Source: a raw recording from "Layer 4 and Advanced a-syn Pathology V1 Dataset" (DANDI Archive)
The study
Alpha-synuclein preformed fibrils, which seed Lewy-like aggregates, were injected into mouse primary visual cortex (V1), and neuronal calcium was imaged there in vivo: layer 4 at 3-6 months after injection, and another mouse line at an advanced stage.

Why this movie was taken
It is one of many runs collected to follow V1 activity after injection; it was not chosen for what it shows and may be uneventful. Live Scnn1a-Cre:GCaMP8s mouse 1303, 5 months after injection; the file does not say whether it got fibrils or was a control. The run is labelled DG, read as drifting gratings; stimulus times are not stored. Two-photon imaging of GCaMP8s, targeted mainly to layer 4 excitatory neurons, which brightens when they fire and does not label aggregates. Left: fluorescence, fixed contrast. Right: same field, dF/F above each pixel's 30th percentile, 0% (black) to +61% (white); fine speckle is noise, embossed edges are tissue motion. 150 frames, 0-59.6 s of clip time, each averaging 4 raw frames (10 Hz), so brief events are blurred; an excerpt (raw frames 528-1127 of 1500), rigidly aligned and smoothed. Bleaching is uncorrected. Scale not recorded.

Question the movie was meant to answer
Which cells, if any, change in fluorescence during this visual stimulation run, when, and are any changes shared across the field?

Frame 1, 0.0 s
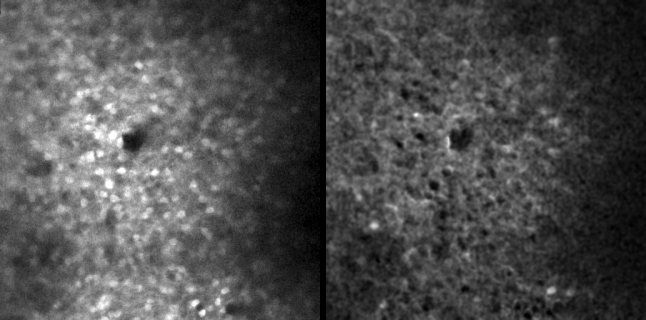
Layer 4 of V1 is the main cortical entry point for visual signals. Its excitatory neurons receive thalamic input from the lateral geniculate nucleus, excite one another, and drive layer 2/3, while local inhibition restrains them. Here their somata form a crowd of small GCaMP8s-labelled spots within hazy neuropil of labelled dendrites and axons, probably with some out-of-focus cells. The sharp dark hole is most likely a blood vessel, which carries no indicator. Labelled signal fades toward one side, from weaker expression or poorer optical access.

When these neurons spike, calcium enters and GCaMP8s brightens. In mouse V1, about 90% of layer 4 neurons respond to some grating (PMC7092962), but each direction favours its own subset, while arousal and locomotion change many cells together. The experiment asks whether alpha-synuclein seeding alters such activity; this mouse's treatment is unknown.

At this moment the network is in a raised, shared state: fluorescence sits about 20% above baseline across the labelled tissue, and the poorly labelled side is raised too. Only a few somata exceed this haze. Many resting-bright cells look like dark pits in dF/F, yet they too are above their own baseline; a haze of similar strength everywhere lifts a bright cell proportionally less. The pits therefore reveal neither silent cells nor lost focus.

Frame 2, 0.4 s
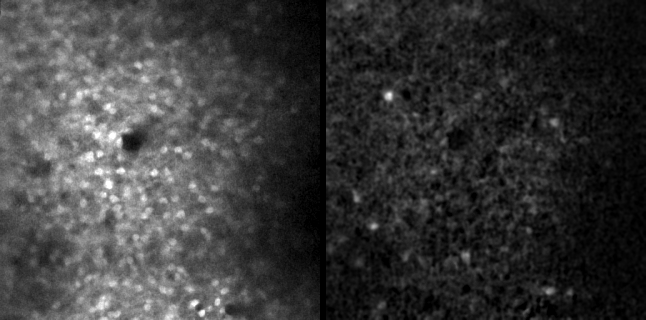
The shared elevation in the network halves within 0.4 s, from about 21% to 10% above baseline, across nearly the whole labelled field. In mouse V1, jGCaMP8s signals fall by half in a median 0.14 s after a grating ends (PMC10060165), so calcium clearing after a tapering volley of population activity is easily fast enough. The vessel's bright rim vanishes at the same moment, so the tissue also moved sideways, but by only a small fraction of a soma's width. That cannot dim every region alike; a change of focus or of overall image brightness is harder to exclude.

Against this quieter background, activity is sparse and cell-specific. One soma on the well-labelled side, above the level of the vessel, jumps from about 30% to 53% while its surroundings fall, which points to a burst of spikes in that neuron. A few others, including one active at the start, remain bright through the field-wide drop, so their calcium signals are not simply part of it. Whether a grating drove them is unknown.

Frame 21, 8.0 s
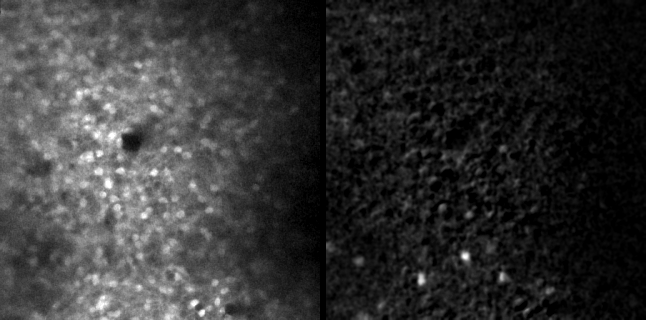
A few layer 4 neurons take turns firing while the network around them passes through a series of brief shared rises. Neuropil sinks about 3% below baseline by 1.6 s, leaps to 19% above it at 2.0 s, and is back at baseline by 2.8 s. Further rises of 13-18% follow at 4.0, 5.2, 6.0 and 7.2 s. Each fades within a second, as GCaMP8s would after a short volley from visual drive or arousal. Their spacing is uneven, so they do not reveal a stimulus clock.

The neuron that switched on at 0.4 s is nearly back to baseline by 1.6 s, then relights to about 45% at 2.0 s, well beyond the haze, which suggests a second burst riding on the shared rise. Well below the vessel, a soma brightens from 2.0 s and stays strong from about 4 s through 8.0 s. A second lights up at 5.6 s and is only now weakening, while a third, faint at 6.8 s, is rising. Signals lasting seconds outlive GCaMP8s decay after one burst, so the first two neurons probably kept spiking, and both carry on through several falls of the haze. Staggered onsets would suit cells with different tuning, but spontaneous firing is equally possible.

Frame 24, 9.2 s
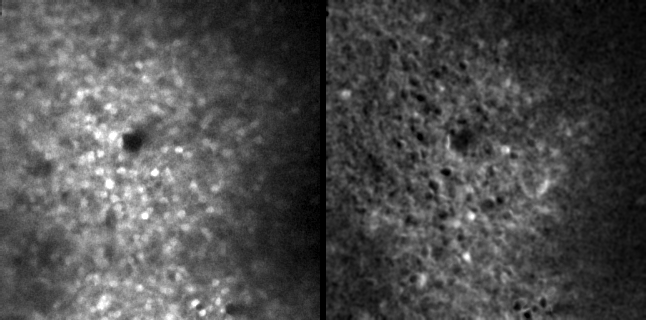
The labelled layer 4 network enters another broadly shared rise, while the three neurons active at 8.0 s fade on their own schedules. Neuropil climbs stepwise, from about 7% above baseline at 8.0 s to 11%, 13% and then 20% at 9.2 s. Synchronous input, from a grating or arousal, could load calcium into many dendrites and axons together; in layer 2/3 of mouse V1, neuropil responds reliably to gratings and its fluctuations are coherent over at least 200 micrometres (PMC5519560). The pits that develop are resting-bright somata brightening proportionally less than the haze, since none falls below its own baseline. The vessel rim does mark a small sideways shift, but sideways shift alone should not raise the whole neuropil.

The trio's two lower somata dim by 8.8 s, before the main rise, suggesting that their firing has slowed or stopped. The one nearer the vessel stays strong through 8.8 s and is weaker at 9.2 s. Meanwhile, a soma at the well-labelled edge appears at 8.8 s and persists. Two nearer the vessel stand out at 9.2 s, but they are seen in only one frame so far, so their recruitment is tentative.

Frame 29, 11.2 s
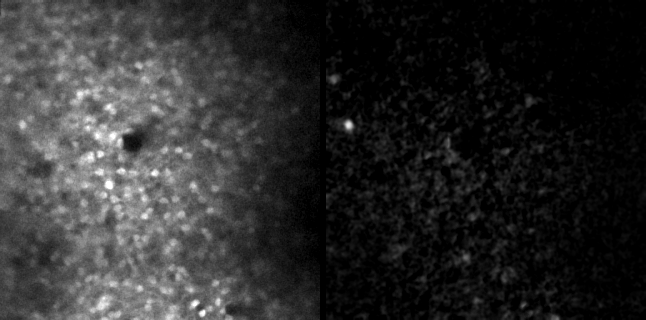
The shared elevation in layer 4 peaks around 9.2-9.6 s at about 22% above baseline, declines over roughly a second, then drops from 11% to 2% between 10.8 and 11.2 s. At 9.6 s the neuropil is at its highest although the vessel rim has vanished, whereas at 10.8 s the rim returns while the haze is weaker. The haze therefore does not track sideways displacement, which strengthens the case for real synchronous input, from a grating or arousal. The pits at 10.8 s are less innocent: a few resting-bright somata dip slightly below their own baseline there, so a small focal change may accompany the decline.

Within this rise, individual neurons keep their own timing. A soma below the vessel sharpens into a compact bright spot at 9.6 s, so its activity looks genuine, then fades by 10.4 s. The soma at the well-labelled edge seen at 9.2 s goes dark, and two others near that edge appear at 9.6 s. One becomes intense by 10.0 s, almost doubling its fluorescence, and still stands more than 50% above baseline in the quiet field at 11.2 s. A fall that slow is not explained by calcium clearing from one burst, so the neuron probably kept firing at a declining rate. Its companion is nearly gone.

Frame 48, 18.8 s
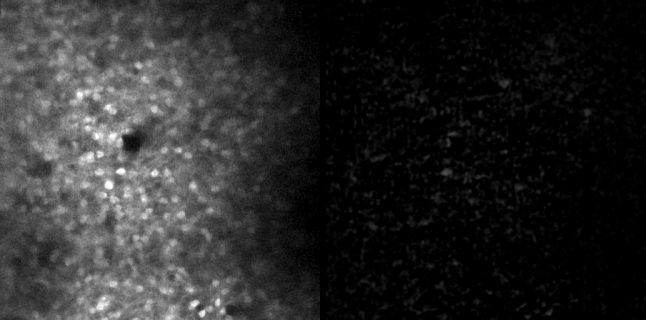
Activity in the labelled layer 4 population stays sparse for several seconds, then is interrupted by brief, field-wide rises. The well-labelled-edge neuron that was intense at 11.2 s fades through 12.4 and 13.6 s and is gone by 15.2 s. GCaMP8s would clear in well under a second, so this neuron probably kept spiking at a falling rate.

Neuropil dips about 4% below baseline near 14.0 s. At 15.2 s a few somata between the vessel and the weakly labelled edge show modest signals. One near that edge brightens by 16.4 s and is nearly lost by 17.6 s. A soma near the lower edge responds more clearly, reaching about 36% above its baseline at 16.4 s, four times the rise of its surroundings, and falling to half that by 16.8 s, as a short burst would. Neuropil is then about 10% above baseline almost everywhere, including the poorly labelled tissue. Scattered out-of-focus neuropil light could carry a real shared rise there, and arousal or visual drive could produce one.

The network drops 4% below baseline at 17.6 s, rebounds to 8% above at 18.0 s and is back at baseline by 18.8 s, so even this quiet stretch keeps fluctuating. A bright soma just below the vessel is slightly elevated, too weakly to call a clear response.

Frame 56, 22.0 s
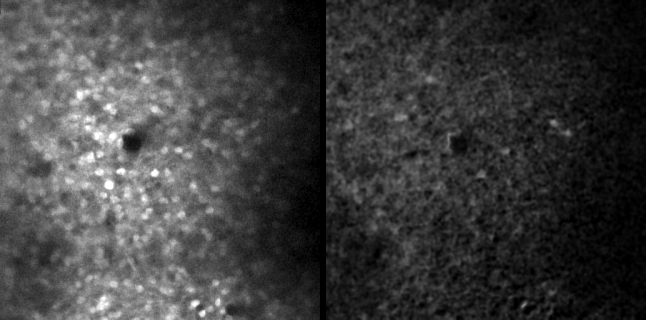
The labelled layer 4 network goes through two short shared rises, separated by a deep lull. Neuropil is 4% below baseline at 19.2 s, 11% above it at 20.0 s and fading at 20.4 s. It then sinks to about 9% below baseline at 21.2 s, the lowest level so far, when no soma stands out anywhere. By 22.0 s it has climbed back to 13% above. The fall lowers quiet, resting-bright cells and their surroundings together while their pattern stays sharp, so a pause in shared input is a better candidate than lost focus, although a fluctuation in overall image brightness is not excluded. The irregular spacing of these rises so far does not suggest a fixed stimulus schedule.

One neuron by the dark vessel at the lower edge peaks at 20.4 s as the neuropil falls and is nearly gone by 20.8 s, which fits a brief burst. At 22.0 s a neighbouring pair near the weakly labelled edge, a soma beyond the vessel and one below it stand out, probably active but seen only in this frame. The weak signal below the vessel at 18.8 s did not persist.

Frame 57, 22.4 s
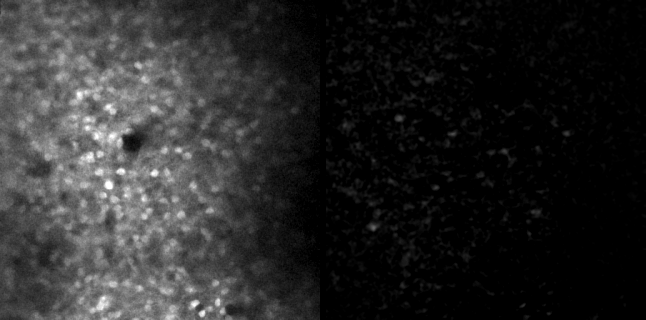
The shared rise in layer 4 ends within 0.4 s. Neuropil falls from about 13% above baseline back to baseline across nearly all the tissue, including the poorly labelled side, and raw fluorescence dims with it. In mouse V1, jGCaMP8s loses half its response in a median 0.14 s (PMC10060165), so a volley that stopped abruptly would leave little glow after 0.4 s. The tissue also had further to fall: it was 9% below this level just before the rise, so some shared signal may still remain. The vessel's rim vanishes at the same moment, but the sideways shift is a small fraction of a soma's width and cannot dim every region alike. A short burst of synchronous input therefore explains the rise and fall well, although a fluctuation in overall image brightness would look similar.

A few somata outlast the collapse. The soma beyond the vessel remains as a dimmer but compact, round spot, so its firing now looks more credible. The soma below the vessel and one of the pair near the weakly labelled edge persist faintly, while the other of that pair is nearly lost. A soma lower on the well-labelled side now stands out modestly, either newly firing or uncovered as the haze clears.

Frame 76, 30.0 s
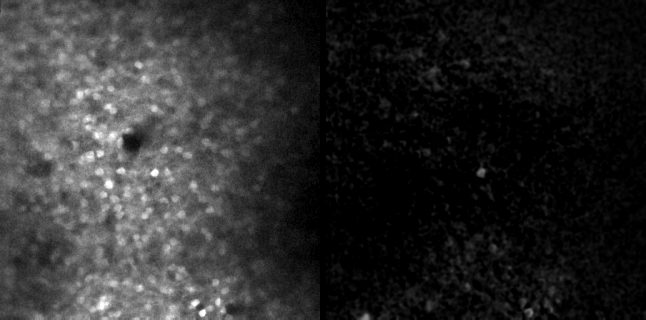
A few layer 4 neurons fire in separate episodes while shared signals come and go around them. At 23.6 s two compact somata light up strongly, one above the vessel and one lower on the well-labelled side. Both are faint by 24.8 s, which suggests brief spike bursts. The lower one was already modestly bright at 22.4 s, so that signal was probably early firing rather than cleared haze.

Neuropil is highest at 25.2 s, about 10% above baseline, with smaller rises of 6-7% at 23.6 and 27.6 s, and falls to a shared low of 7% below baseline at 29.6 s. At 26.4 and 28.8 s the vessel rim is bright but the haze stays at baseline, so sideways displacement does not lift the neuropil. Synchronous input remains the better candidate.

At 27.2 s a resting-bright neuron just below the vessel, toward the weakly labelled side, and two somata lower down brighten together. The lower pair fades first, whereas the resting-bright neuron weakens, then strengthens again to 16% by 30.0 s against near-baseline surroundings, which looks like a second, cell-specific bout of firing. A soma at the field's lower edge is bright from 27.6 s, dims to 29.2 s and is rising again by 30.0 s.

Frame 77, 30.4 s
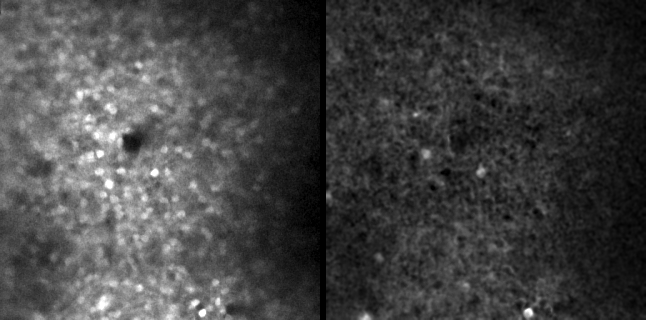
The labelled layer 4 tissue moves into another shared rise within 0.4 s, lifting neuropil from near baseline to about 15% above it nearly everywhere. GCaMP8s is fast enough to report a synchronous volley this abruptly. Sideways displacement hardly changes between these two moments, which removes motion in the plane as the cause. The few dark pits near the vessel are resting-bright somata that brighten too, only less in proportion than the haze. Shared visual or arousal-related input is therefore the leading explanation, with an overall change in image brightness not excluded.

One neuron rises well beyond the haze. A soma beside the lower-edge vessel, faint at 30.0 s, becomes intense, probably from a new spike burst. Another, beside the vessel on the well-labelled side, gains only slightly more than its surroundings, so its own firing is uncertain.

The neuron that rose by 30.0 s stays bright but gains little as its surroundings lift, consistent with its own ongoing or decaying activity. The other lower-edge soma also persists.

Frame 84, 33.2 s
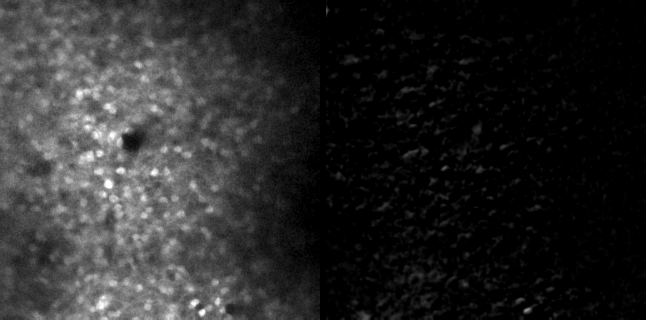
The layer 4 network holds a fluctuating shared rise for more than a second, then lets it drain back to baseline. After a dip to 11% above baseline at 30.8 s, neuropil peaks near 18% at 31.2 s and is still 13-14% up at 32.0 s. It then falls through 9, 5 and 0% at 0.4 s steps to 33.2 s. This decline is several times slower than GCaMP8s clearance, so shared input probably tapered rather than stopping at once. The parallel streaks at 33.2 s mark a sideways shift of a small fraction of a soma's width; they show up because the haze has gone and do not explain its loss.

Active neurons change over during the rise. The soma below the vessel toward the weakly labelled side merges with the haze by 31.2 s and is lost by 32.0 s, and the intense lower-edge neuron is no longer distinct by 31.2 s. A neuron just beyond the vessel stands out at 32.0 s, peaks near 32.4 s and dims by 32.8 s as the neuropil falls, consistent with its own spike burst. The well-labelled-side soma that brightened slightly at 30.4 s stays level as the haze climbs past it, which fits little firing of its own.

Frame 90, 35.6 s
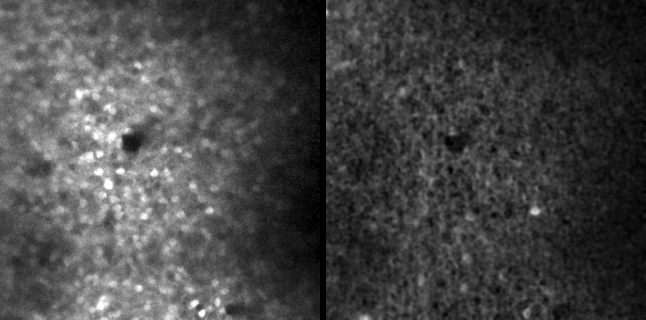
The layer 4 network passes through several rapid shared swings, while one neuron shows a clear response of its own. Neuropil rebounds to 10% above baseline at 33.6 s, weakens, partly returns at 34.4 s, dips just below baseline at 34.8 s, then recovers to 16% by 35.6 s. The streaks at 34.4 and 34.8 s mark sideways displacement, yet they accompany both a rise and a fall, so displacement does not set the level of the haze. Repeated short volleys of shared input remain plausible. The pits at 35.6 s are resting-bright cells that also brightened, only less in proportion.

The neuron below the vessel, near the weakly labelled edge, appears at 34.4 s, is faint and distorted at 34.8 s, then becomes intense and compact by 35.2-35.6 s. Its raw fluorescence also rises while similar neighbours stay near the haze, making cell-specific spiking likely. A soma lower in the tissue stands out from 34.0 through 35.2 s and then fades, so its activity seems to outlast the motion. A brief signal between that cell and the vessel at 33.6-34.4 s is less certain.

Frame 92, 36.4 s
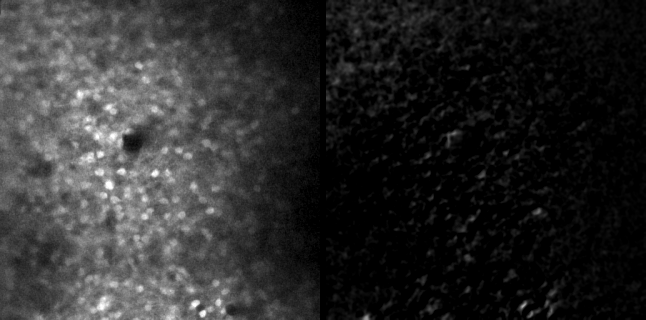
The shared elevation in layer 4 drains in two steps, from 16% above baseline at 35.6 s to 11% at 36.0 s and about 1% by 36.4 s. The decline is slightly uneven: at 36.0 s the well-labelled side is a few percent lower than the tissue toward the weakly labelled edge, and at 36.4 s only the uppermost tissue keeps about 5%. Shared input that ended at slightly different times across the field, with GCaMP8s clearing behind it, would produce this. Slanted streaks, a vessel rim and crescents beside lower-edge somata show that the tissue moved sideways as well, but only by a fraction of a soma's width, and the displacement hardly changes during the larger drop. Motion therefore explains the edges better than it explains the fall.

The neuron near the weakly labelled edge stays strong at 36.0 s, supporting its own response, then is weaker and smeared at 36.4 s. It still exceeds its surroundings, so its firing seems to be waning. Two somata below the vessel stand out at 36.0 s, then smear, so their activity remains tentative.

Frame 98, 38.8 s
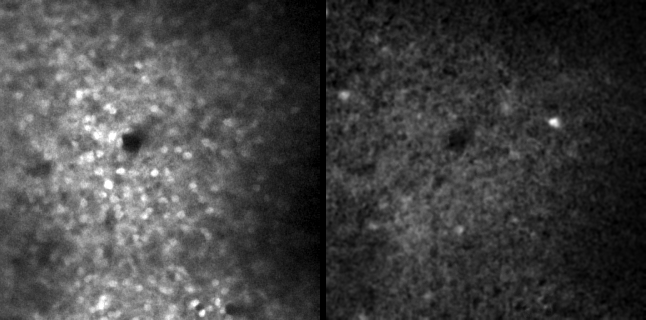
A few layer 4 neurons fire in succession while the shared signal keeps swinging. One neuron well below the vessel appears at 37.2 s, peaks at 37.6-38.0 s and fades to a faint spot by 38.8 s, too long for a single burst, so it probably spiked repeatedly. At 37.2 s the resting-bright neuron just below the vessel, on its weakly labelled side, also relights to about 17% while its surroundings rise only 4%, a further short bout of firing. A soma at the well-labelled edge switches on at 38.0 s, brighter in raw fluorescence too, and is still visible at 38.8 s. By then a third neuron, beyond the vessel toward the weakly labelled side, has become intense. The neuron still active at 36.4 s is nearly gone by 38.0 s, so its episode has ended.

Neuropil rises to 9% above baseline at 37.6 s, falls to 3% below it nearly everywhere by 38.4 s, then rebounds to 15%. This swing comes with few streaks and no vessel rim, so a real lull followed by synchronous input is plausible. The cell well below the vessel and the soma at the well-labelled edge stay visible through the lull, so their signals are not simply part of the shared one.

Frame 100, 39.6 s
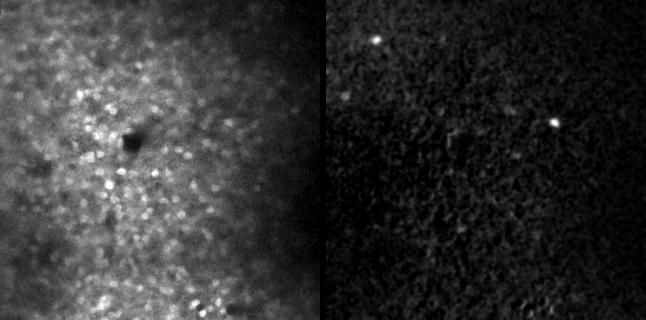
Two layer 4 neurons keep strong calcium signals while the shared elevation drains away beneath them. The neuron beyond the vessel, intense at 38.8 s, stays compact and bright through 39.6 s, so it probably kept spiking rather than giving one brief burst. A second, in the upper well-labelled tissue, switches on by 39.2 s and remains strong. It rises while its surroundings dim, which makes its own spiking likely. Their different onsets show recruitment one cell at a time, whether by a grating or spontaneously.

The earlier pair is waning: the soma at the well-labelled edge is still visible but weak, and the one well below the vessel is almost lost, consistent with calcium clearing.

Neuropil halves from 15% to 8% above baseline by 39.2 s, then eases to about 6%, so the network is quieter but still mildly raised, most in the upper tissue and least around and below the vessel. Fading synchronous input explains this simply. The vessel rim and the crescents beside lower-edge somata mark a slight sideways shift, which should not lower the whole field.

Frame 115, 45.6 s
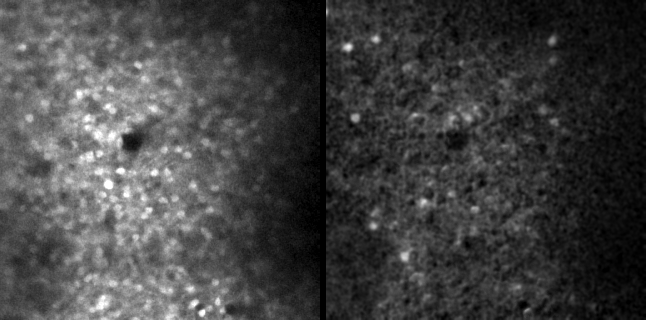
Layer 4 neurons hand activity from one cell to a group that switches on together and then returns. The pair active at 39.6 s weakens by 40.8 s and is nearly lost by 41.6 s, while a neuron above the vessel, toward the weakly labelled side, is bright from 40.0 to about 41.2 s. Neuropil sinks to 7% below baseline at 42.0 s with few streaks, so reduced network activity is plausible, then rebounds to 13% by 42.4 s.

At 42.8 s about six somata, all on the well-labelled side, stand out at once while the neuropil barely changes. One in the upper corner, lit since 42.4 s, more than doubles its fluorescence, and its neighbour, one of the earlier pair, relights beside it. Because the surrounding haze does not rise, these cells probably fired together through shared drive or mutual excitation. The two corner cells persist, decaying slowly, through a shallower lull of 3% below baseline at 44.8 s. The other four fade by 43.2-43.6 s and reappear more weakly at 44.0 s.

At 45.6 s, as neuropil returns to 15%, the other four relight with several scattered somata, having been near baseline at 45.2 s. Recurrence of the same set suggests a common input or a linked ensemble, though a repeated grating could also do it.

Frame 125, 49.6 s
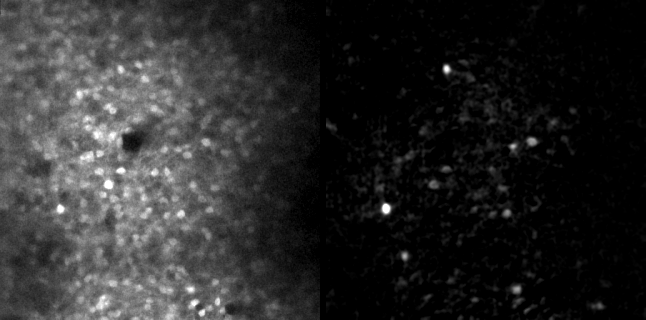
The layer 4 network produces its richest shared episode so far, and one set of active neurons gives way to another within it. Neuropil and about a dozen strongly active somata rise together by 46.4 s, when the haze reaches 24% above baseline, as shared visual drive or arousal could cause. Three neurons, two toward the weakly labelled side and one well below the vessel, stand 60-95% above baseline at 46.8 s. They decline steadily, by a third to a half by 47.6 s, and are almost quiet by 49.2 s, so they probably kept firing at a falling rate.

Meanwhile a cluster beyond and below the vessel has appeared by 47.6 s. Some of its cells are ring-shaped, as expected when GCaMP8s fills the cytoplasm but not the nucleus, so these look like real somatic signals. A changed stimulus could cause this turnover, as could spontaneous firing.

Neuropil drains over about three seconds, upper tissue first: at 48.0 s the top is near 4% while the lower tissue is still near 18%. So uneven a fall is not a uniform change in image brightness and suggests activity ebbing regionally, though a slight focal change is possible. By 49.6 s the field is at baseline. A neuron on the well-labelled side, new at 48.8 s, stays intense, and another above the vessel persists from 47.6 s, so both probably kept spiking.

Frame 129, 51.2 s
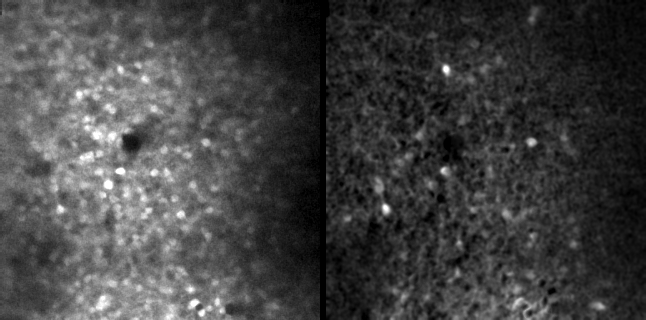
The layer 4 network sinks into another deep lull, comparable to several earlier ones, then rebounds. Neuropil falls to 4% and then 6-7% below baseline almost everywhere at 50.0-50.4 s, returns to baseline at 50.8 s and rises to 14% above it by 51.2 s. Through the lull the surviving somata stay compact and in place, with no vessel rim, so reduced network firing is plausible. What sets this lull apart is that several neurons stay clearly active within it, which shows that strong firing in single cells can outlast the shared signal. The rebound lifts resting-bright somata and neuropil together, as renewed shared input would.

The intense neuron on the well-labelled side peaks near 50.0 s and then dims gradually, in raw fluorescence too, as expected if its firing is waning. The cells above and beyond the vessel weaken by 50.4 s and brighten again with the haze, so renewed spiking or the shared signal could explain their recovery. A resting-bright neuron just below the vessel stands out only at 51.2 s, at 26% against 10% around it. Its raw fluorescence also rises, which suggests new firing.

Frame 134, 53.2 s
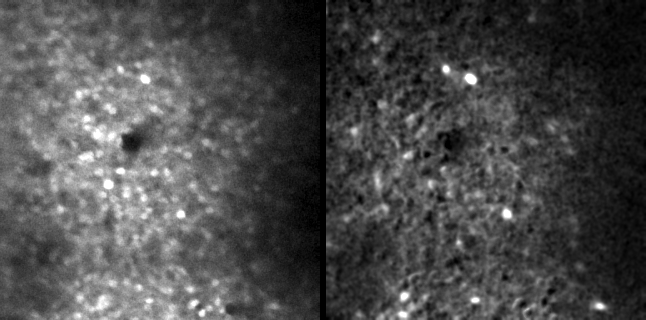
The layer 4 network replaces its active neurons again, and this handover spans a brief dip in the shared signal. Neuropil falls to 9% above baseline at 51.6 s, climbs to 20% by 52.4 s and holds near 19% through 53.2 s. A plateau of about a second needs sustained shared input, from a grating or arousal, since GCaMP8s would otherwise clear within it.

A neuron below the vessel, toward the weakly labelled side, lights up during the dip, is intense by 52.0 s and remains strong at 53.2 s, so it probably fired repeatedly; it had also been active near 48.8 s. The persistent cell above the vessel is rejoined by its neighbour, which was active at 46.8-47.6 s and now climbs from faint at 51.6 s to intense by 52.8 s. Raw fluorescence rises in both. A thin line running from this neighbour at 52.4 s could be its calcium-filled dendrite. Another soma beside the first of these neurons flashes at 52.4 s and is fading by 53.2 s, and four somata near the lower edge also join.

The earlier cells on the well-labelled side and beyond the vessel are fading. The neuron just below the vessel outlasts the dip and stays slightly above the haze, which strengthens the tentative case for its firing.

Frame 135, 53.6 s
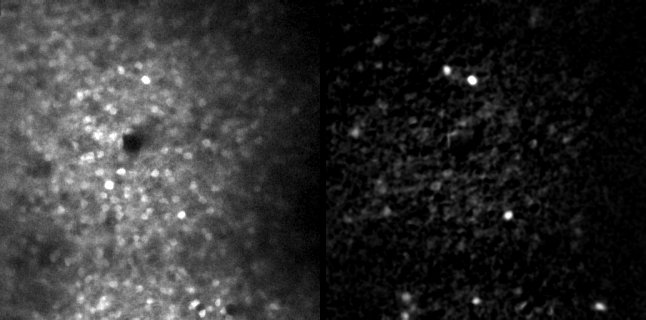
The shared elevation in layer 4 falls within 0.4 s, while the strongest recent responders keep their calcium signals. Neuropil drops from about 19% to 3% above baseline. GCaMP8s clears by half in roughly 0.14 s in mouse V1 (PMC10060165), so an abrupt end to synchronous input would produce a fall of this speed. The vessel and bright somata do shift together by a small amount at the same moment, so the tissue moved, and a focal change may add to the drop. A behavioural event that both moves the brain and changes arousal could link the two, but behaviour was not recorded here.

The pair above the vessel and the neuron below it, toward the weakly labelled side, remain compact and bright against the dark surroundings, so their signals are not simply part of the haze. Continued spiking or residual calcium would both fit over one frame. The four lower-edge somata behave unevenly: the two on the well-labelled side weaken most, whereas the other two hold their contrast against the surroundings. Different firing is a simpler reading than a loss shared by all.

